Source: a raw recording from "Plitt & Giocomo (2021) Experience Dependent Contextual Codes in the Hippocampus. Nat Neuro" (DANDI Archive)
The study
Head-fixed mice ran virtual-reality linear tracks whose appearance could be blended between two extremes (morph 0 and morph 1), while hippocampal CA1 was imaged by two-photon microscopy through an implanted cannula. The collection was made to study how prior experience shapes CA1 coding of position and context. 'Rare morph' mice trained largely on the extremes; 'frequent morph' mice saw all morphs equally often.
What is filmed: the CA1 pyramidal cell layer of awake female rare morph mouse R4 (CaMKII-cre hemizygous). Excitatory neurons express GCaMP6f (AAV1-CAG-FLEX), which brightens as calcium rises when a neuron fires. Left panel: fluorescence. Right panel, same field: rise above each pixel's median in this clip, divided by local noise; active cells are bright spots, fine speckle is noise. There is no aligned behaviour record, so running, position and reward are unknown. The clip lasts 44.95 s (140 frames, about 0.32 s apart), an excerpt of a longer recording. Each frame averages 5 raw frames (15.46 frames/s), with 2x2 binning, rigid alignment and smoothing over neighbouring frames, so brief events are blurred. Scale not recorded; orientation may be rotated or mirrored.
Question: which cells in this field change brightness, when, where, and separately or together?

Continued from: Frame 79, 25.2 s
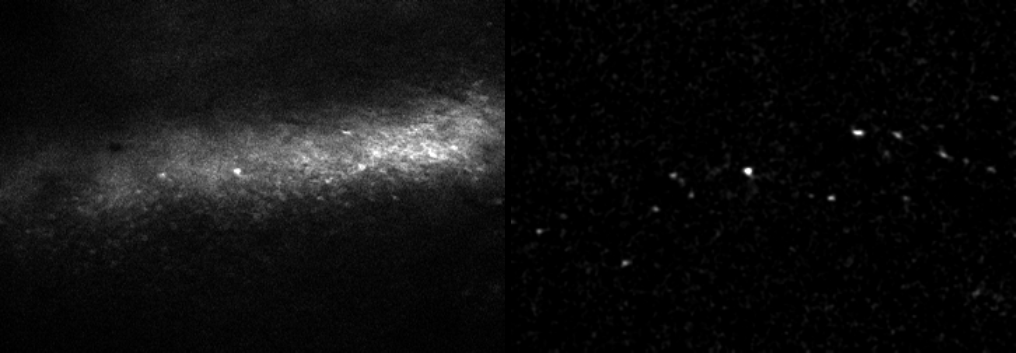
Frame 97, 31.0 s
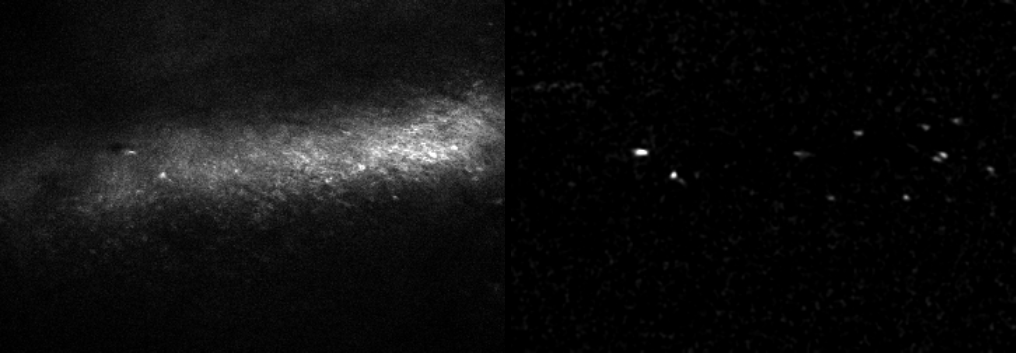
Activity thins to a few pyramidal cells that fire repeatedly, then nearly lapses before several light again. The soma that flared at 25.2 s is still strong at 26.2 s but faint by 27.2 s, while its bright-end coincident cell stays lit, rising and dipping, to 29.1 s. Their uncoupling weakens the case for sustained shared drive. At the bright end the edge soma fires again at 26.2 to 26.8 s, its thin taper reappearing with it, which strengthens the reading of that taper as its proximal dendrite.

The dim-stretch soma that was bright from 22.6 s persists as a series of events, strongest near 26.8, 28.5 and 30.7 s, so one cell is being driven again and again. The faint spot touching it may be its dendrite or a neighbour. A nearby cell joins only around 29.1 s, and a flat cell lights near 27.8 s, is faint by 29.1 s, then returns more strongly at 30.7 to 31.0 s, implying renewed spiking.

At 29.8 to 30.1 s almost every cell is dim except the 25.2 s soma, which briefly fires again; by 31.0 s the flat cell, the persistent soma and several bright-end cells are lit. The inactive layer looks unchanged through the lull, so reduced excitation or stronger inhibition explains it better than a focal shift.

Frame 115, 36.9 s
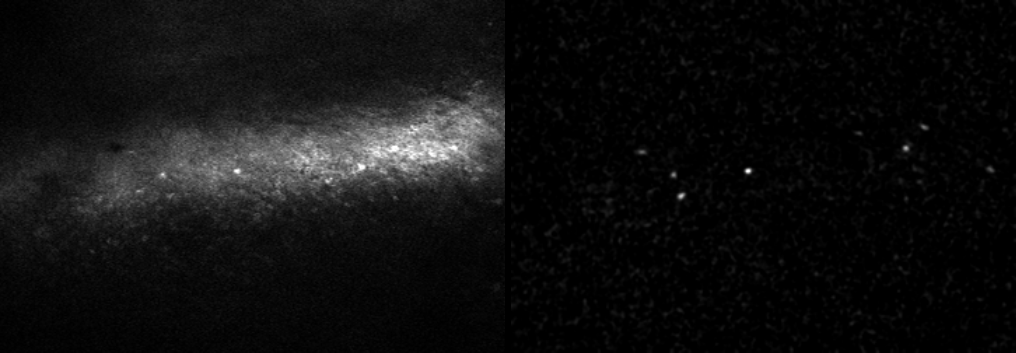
Two separated pyramidal cells toward the bright end now repeat their joint activity, the best sign of coupling so far. Both belonged to the group recruited at 21 to 22 s. Both are weakly lit at 31.0 s, strong at 32.0 s, unequal at 33.0 s, dark by 34.0 s and strong again at 35.9 s, before dimming together. A soma between them stays bright from 33.0 to 35.9 s, so a focal shift alone explains this poorly. Three shared episodes make recurrent shared input or similar tuning plausible, yet the pair is not locked: one fired largely alone from 25 to 29 s.

In the dim stretch, firing passes between individual cells. The flat cell and the persistent soma fade by 32.0 s. A neighbour, faint then, is intense at 33.0 s with a thin taper, probably its proximal dendrite. It weakens as a second neighbour takes over at 34.0 to 34.9 s. That cell nearly fades by 35.9 s, then partly recovers at 36.9 s, suggesting renewed spiking. Closer to mid-band, the soma that flared at 25.2 s fires strongly again from 35.3 to 36.5 s, overlapping the bright-end pair.

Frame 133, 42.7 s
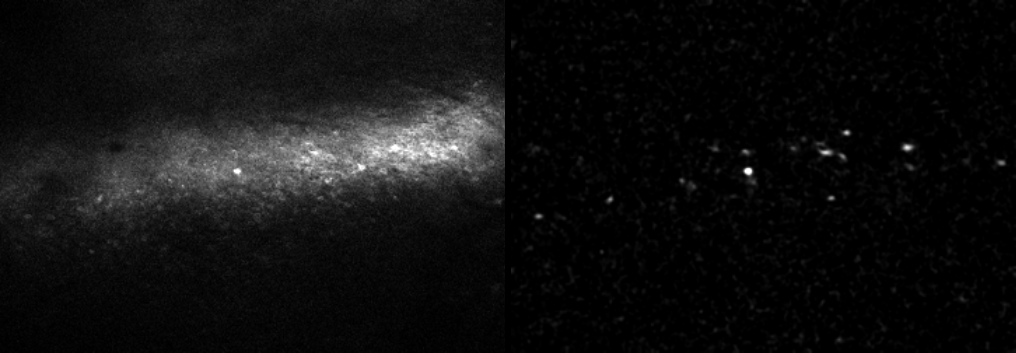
Activity thins, is broken by one brief joint flash, then returns across much of the band, partly through cells that had already fired. After a near-silent frame at 37.5 s, at least four sources light together at 37.8 s, two neighbours in the dim stretch, one mid-band and one at the bright end, and all but one are nearly dark by 38.8 s. Their shared onset while the inactive layer stays unchanged makes this the clearest candidate for a short synchronous population event, though behaviour and ripples were not recorded. The flat dim-stretch soma, active at 27.8 and 31.0 s, then dominates with peaks near 38.5 and 40.1 s and is lost by 41.7 s.

Toward the bright end, the previously repeating pair fires apart: one member weakly at 39.5 s, the other strongly from 40.7 to 41.7 s with different neighbours. An elongated brighter-part cell peaks at 41.7 s and dims as adjacent sources light, while a dim-stretch soma flares and declines on similar timing.

The mid-band soma, faint since 37.8 s, fires strongly again from 42.0 s with three distant sources, and a bright-end soma and others follow at 42.4 to 42.7 s, when about ten sources are lit. The stagger favours overlapping recruitment over a single burst; a small focal shift could add some.

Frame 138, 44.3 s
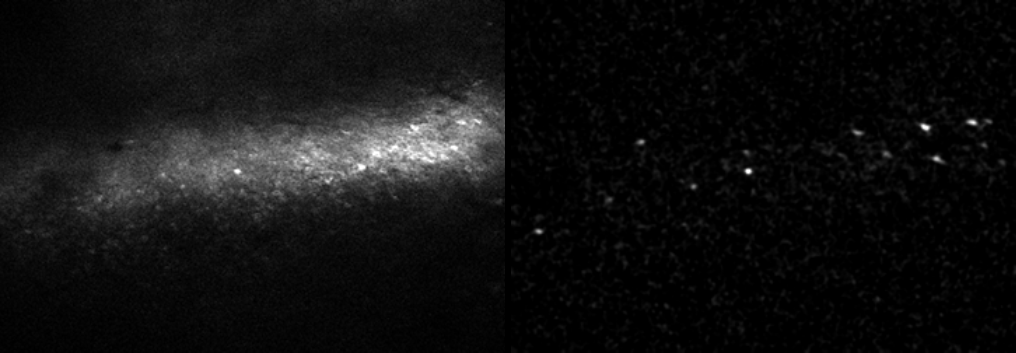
The population event at 42.7 s disperses as other pyramidal cells take over, so its members did not keep firing jointly. Most weak sources are gone by 43.0 s, and the bright-end soma fades from 43.3 s. The mid-band soma stays lit throughout, probably with continued spiking. Beside the earlier elongated brighter-part cell, a neighbouring source that took over at 42.7 to 43.0 s becomes a dim ring by 43.3 to 43.7 s, probably a soma whose nucleus largely excludes GCaMP6f, though a slight focal change may have exposed it.

Three distant sites rise together, faint or absent at 43.0 s and clear at 43.3 s: a touching pair near the bright end, a cell at the dim stretch's margin and a dim-end soma beside the one lit earlier. They then separate: the margin cell fades after 43.7 s, while the others hold to 44.0 s. A common trigger is possible, but not sustained coupling.

Toward the bright end, recruitment is staggered again: one cell peaks at 44.0 s, a tapered soma builds from 43.7 s, and two others become strong only at 44.3 s.

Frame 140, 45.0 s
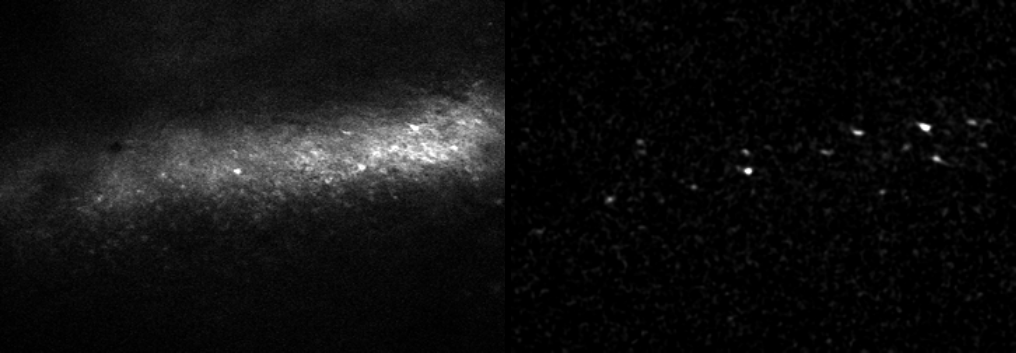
The clip ends with another partial handover rather than a population-wide burst. Toward the bright end, two pyramidal cells already lit at 44.3 s strengthen together by 44.6 s and stay strong at 45.0 s, while two close sources beyond them dim. They are the same pair that shared activity at 22 to 23, 32 and 36 s, so they reunite for a fourth time after firing apart at 39.5 and 41 s. Similar tuning or a common input is now more likely than chance, but their firing is not obligatorily linked. The tapered soma peaks near 44.6 s and keeps its taper as it weakens slightly, so this probable proximal dendrite has not yet cleared its calcium. The mid-band soma brightens again after a slight dip, implying repeated spiking, and a weaker neighbour rises beside it.

Far away, the dim-end soma is lost by 44.6 s and the cell at the dim stretch's margin fades, as another dim-stretch soma brightens. Most changes share one step, so slight focal movement may contribute, and smoothing at the clip's end may exaggerate the stability afterward.

Over the whole clip, sparse, changing subsets dominate, falling from about 17 lit sources at a time in the first 10 s to 5 or 6 between 30 and 40 s before a partial recovery. Local overlap and joint reactivation occur without lasting synchrony. Whether these turns encode position or context cannot be judged without behaviour.

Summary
CA1 pyramidal cells fire sparsely: excitation brings a few to spike while inhibition probably keeps most quiet, and GCaMP6f outlasts their spikes. Throughout this clip a small active set kept changing, and it shrank: about 17 sources were lit at a time in the first 10 s, 5 or 6 between 30 and 40 s, then more at the end. Layer brightness held steady, so bleaching does not explain the fall; a change in behaviour or network state might. Early firing passed between local clusters: the dim stretch (2.3 to 5.2 s), mid-band (4.9 s) and the brighter part (5.5 to 6.8 s), where one large soma, already lit at the start, decayed slowly until about 9 s. A triangular mid-band soma and several distant cells brightened near 11.6 s; it fired again at 14.2 s, followed by a flat neighbour. About seven bright-end cells joined over roughly a second near 21 to 22 s, then decayed separately. From then on a few cells recurred: one dim-stretch soma fired repeatedly from 17 to 31 s. Activity thinned near 30 and 39.8 s, recovering to about ten sources by 42.7 s. The clip ended with a mid-band soma and two bright-end cells strongly lit. Slight focal movement, most evident near 13 to 15 s, may have exaggerated some shared changes.

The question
The movie answers partly. Different pyramidal cells, mostly within the layer, brighten at different times, usually separately or in brief overlaps. The most sources were lit near 5.8 s, many weakly; the strongest local recruitment came at 21.3 to 22.0 s, with staggered onsets. The clearest shared onset was at 37.8 s, when at least four sources spread along the band lit together and mostly faded within a second. Two bright-end cells were active together four times, at 21.7 to 23.6, 32.0, 35.9 and 44.6 s, the best evidence of coupling, yet each also fired alone. No lasting synchrony appeared. Order within about 0.3 s is blurred, and place or context coding cannot be judged without behaviour.

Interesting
1. The two bright-end cells share four episodes, and their traces correlate (r about 0.7) more than at any tested time shift within this clip. Between episodes one fires largely alone at 25 to 29 s and the other at 40.7 to 41.7 s. Similar tuning or partly shared input could produce this. Identity is fairly sure, the cause is not, and the pair was picked after the fact. Test it in the full recording, then against track position. A mid-band soma overlaps them at 35.9 and 45.0 s, but its correlation with one member is no stronger than shifted traces can give.

2. The large brighter-part soma stays conspicuous in raw fluorescence at 12.9, 25.2 and 45.0 s, long after its main event. It could have frequent firing, high resting calcium or excess GCaMP6f. Brightness is clear, cause unknown. Compare its transients with its neighbours', check for nuclear filling, and image at a calcium-independent wavelength.

3. Fine processes near the triangular and flat somata lose signal first, at 12.3 to 12.6 s and by 16.2 s. This may be faster dendritic clearance, with moderate confidence because focus may contribute. Fast multi-plane imaging of sparsely labelled cells with a structural marker would test it.

